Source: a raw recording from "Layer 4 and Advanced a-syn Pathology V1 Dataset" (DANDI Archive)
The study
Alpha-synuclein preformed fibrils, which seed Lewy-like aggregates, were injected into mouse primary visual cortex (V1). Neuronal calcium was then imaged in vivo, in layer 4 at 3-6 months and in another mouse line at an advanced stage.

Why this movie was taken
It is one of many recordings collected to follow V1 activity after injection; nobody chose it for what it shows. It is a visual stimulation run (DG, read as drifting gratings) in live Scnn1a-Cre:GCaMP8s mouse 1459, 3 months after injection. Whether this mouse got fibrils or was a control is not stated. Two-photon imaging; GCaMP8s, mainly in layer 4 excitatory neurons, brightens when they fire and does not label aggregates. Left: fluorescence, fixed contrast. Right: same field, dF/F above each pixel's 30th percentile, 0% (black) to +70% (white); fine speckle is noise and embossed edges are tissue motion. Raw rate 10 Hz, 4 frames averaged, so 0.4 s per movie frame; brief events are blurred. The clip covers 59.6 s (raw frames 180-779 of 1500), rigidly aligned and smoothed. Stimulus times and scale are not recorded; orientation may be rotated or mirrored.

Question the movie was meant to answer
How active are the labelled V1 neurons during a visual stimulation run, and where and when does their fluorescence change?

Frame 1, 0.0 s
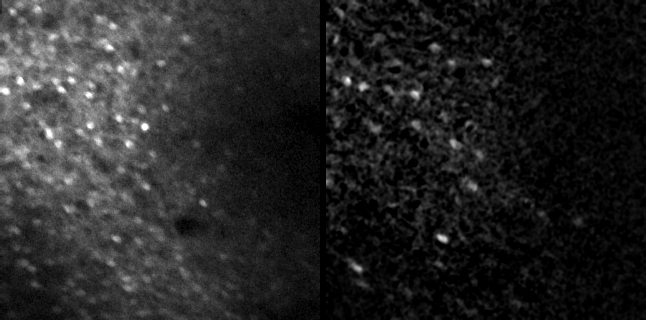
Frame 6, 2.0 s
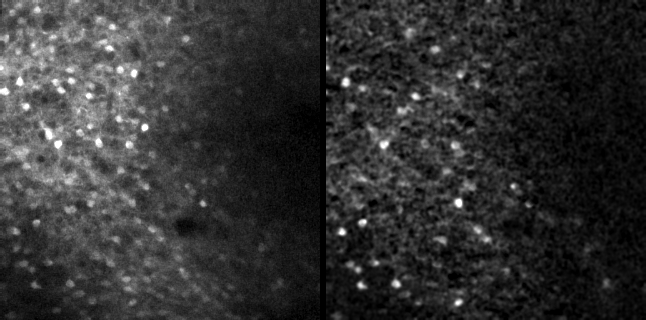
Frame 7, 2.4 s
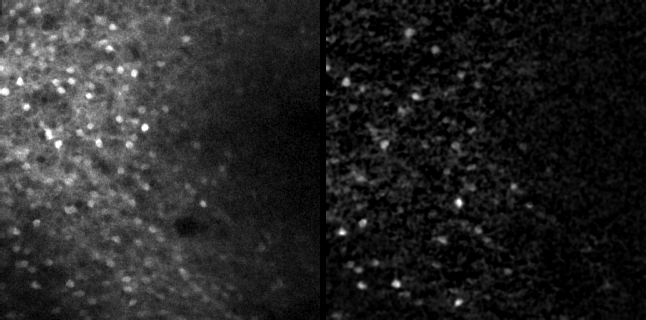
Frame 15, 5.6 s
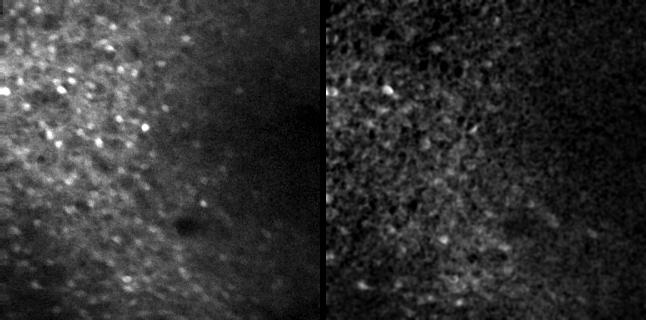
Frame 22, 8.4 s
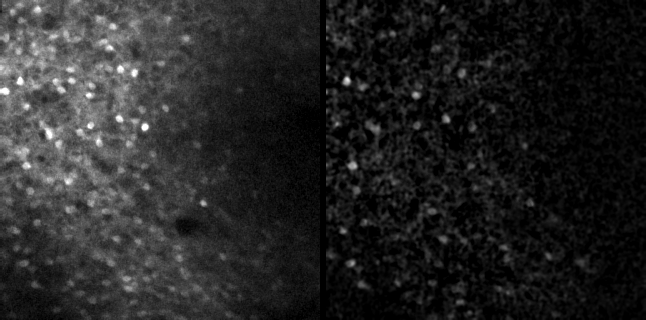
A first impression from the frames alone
Field-wide fluorescence rises and falls on a cycle of about 4 s, by about the same fraction in bright and dim tissue. Seen: broad haze peaks near 2.0, 6.0, 9.6, 14.0, 17.6, 21.2, 28.4, 36.0, 45.6 and 50.0 s, with deep troughs between them, several in sharp, aligned frames. My summary records the same period in other recordings and no such period in image displacement. Established: V1 neuropil follows drifting gratings. Inference: a stimulus cycle loading dendrites and axons is the likeliest biological cause. The equal fractional change leaves a multiplicative brightness change, or slower light absorption by blood vessels, as rivals. Some steps within 0.4 s look too fast for blood flow alone.

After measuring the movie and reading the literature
Visual cortex haze brightens every four seconds
The diffuse glow between labelled nerve cells in mouse visual cortex carries a rise and fall every 4 seconds in all six recordings checked; a repeating visual stimulus, whose times were not stored, is the likeliest cause, and such responses are already known.

First, what could not be tested. Stimulus times are missing, no dark or stimulus-off run was offered, and there is no calcium-insensitive channel. The cause below is therefore inferred.

What is seen is firm. The diffuse fluorescence of this V1 field carries a line at 0.25 Hz, about 3.7% in amplitude and a quarter of the variance. The line is present in 6 of 6 grating runs from four mice; no other frequency is shared by even three of the six. It is the tallest peak in five and fifth in one. The reader's '4 s cycle' thus sits on larger irregular changes rather than being a clean rhythm. An exact 4 s period common to four animals suggests an external clock, most simply a grating trial. Timing from run start agrees in four of six runs, but overall only at p=0.058.

The second claim, the same fraction everywhere, holds for broad brightness classes and fails locally. In the main movie the amplitude varies about two-fold between blocks, in a map that repeats across alternate cycles; four of six movies show this strongly and two weakly. One vessel-like hole follows the field about half as steeply as its surround. Bright unclipped cell bodies follow less steeply than their surrounds in 6 of 6 movies, by 10-25%. In each movie's largest rise the same holds in five; rec_16239241 shows no difference.

These results exclude a pure laser, detector or screen-light origin as the whole story. They do not exclude a shared gain: the fine static pattern also brightens with the field, at slopes of 0.52-1.01. Blood absorption remains the serious rival. In V1 GFP responds to gratings, and its population averages can resemble calcium signals, although the published response is a decrease. Field rises of 11-27% in 0.8 s favour calcium. Axial motion is untested; lateral residual motion gives chance-level results. Four-frame averaging could in principle fold a faster body rhythm to 0.25 Hz, but it would have to match in four mice.

The best account, at about 75%, is ordinary: repeated visual trials load calcium into the dendrites and axons of the labelled population, blurred by out-of-focus light. Reliable, far-reaching grating responses of neuropil are published for V1 layer 2/3, and Scnn1a layer 4 neuropil responses to gratings too. The record reports no result, and no paper for the dataset was found. Nothing here bears on synuclein, because injection status is unknown. The useful residue is a caution: cell traces from these runs need a local neuropil correction, because the haze is not uniform.

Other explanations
1. Blood-vessel light absorption, about 12% as main cause, likely some share. For: PMC12119086 finds GFP responses to gratings in V1, and states that average population GFP responses can be similar to those of calcium indicators, with a similar fraction of responsive neurons. Against: that grating response is a decrease and vessel and neuropil ROIs behave alike there; here the vessel differs (n=1) and the field rises 11-27% within 0.8 s at its largest rises. Without stimulus times, recovery from a decrease cannot be told from a rise.
2. Axial motion locked to the stimulus, about 5%: not testable here. Lateral residuals: 2 of 24 motion tests (four axes in six movies) at p<0.05, about chance.
3. Purely multiplicative laser or detector gain, about 3% as sole cause. Against: soma slopes below surround in 6 of 6, repeatable maps in 4 of 6. For: one component holds 51-80% of block variance and in 16239241 the pattern slope is 1.01.
4. Screen light in the detector, about 2%: would add equal counts everywhere, and does not.
5. Spontaneous rhythm, arousal or an aliased body rhythm, about 3% for the exact line, since four mice would need the same 4 s; plausible for much of the other variance.

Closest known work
Nearest: PMC5519560 (opened, passages): mouse V1, OGB and GCaMP6s, gratings; neuropil strongly modulated, more reliable than nearby cells, coherent over 200 um. Same: diffuse, coherent, repeatable signal. Differs: layer 2/3, 0.5-0.6 s gratings with 1.5 s gaps and known stimulus times.
PMC6971207 (opened, passages): Scnn1a-Cre layer 4 GCaMP6f; presumptive neuropil responds to phase-reversing gratings. Differs: one-photon prism endoscope, familiarity question.
PMC12119086 (opened, passages): GFP changes with gratings in V1 from hemodynamic occlusion; the main rival's mechanism.
PMC8643497 (opened, passages): striatal fibril mice, GCaMP6s in S1; neuropil subtracted as contamination.
Left as new: only that these particular Scnn1a:GCaMP8s runs carry a 4 s line and a non-uniform gain map.

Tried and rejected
Run-start phase locking: suggestive only (p=0.058). Longer fixed trial sequence: no common period in autocorrelation at 4 s multiples. Dark-level error as the source of the gain map: 7% in main, but 33-35% in 16239351 and 16239132. Recovering the applied rigid shifts from padded edges failed, so only residual motion was tested. Dark spots in the dF/F panel at frames 45-46: picked after the fact, and two of three bright somata checked were partly clipped by the display, so replaced by an unselected unclipped set. Injection control for pattern gain returned 0.92-1.21 with base -0.09 to 0.21, so that test carries about 0.2 uncertainty. One script failed in formatting and was rerun.
Processing: gamma and fixed contrast were inverted; the right panel was not measured. Averaging of 4 raw frames to 2.5 Hz could fold a rhythm near 2.25 or 2.75 Hz to 0.25 Hz, though strongly weakened; the 10 Hz data were not available to test it. The excerpt gives 15 cycles and a resolution near 0.017 Hz. Rigid alignment and 0.5 px smoothing cannot make a field-wide 25% change (inference).

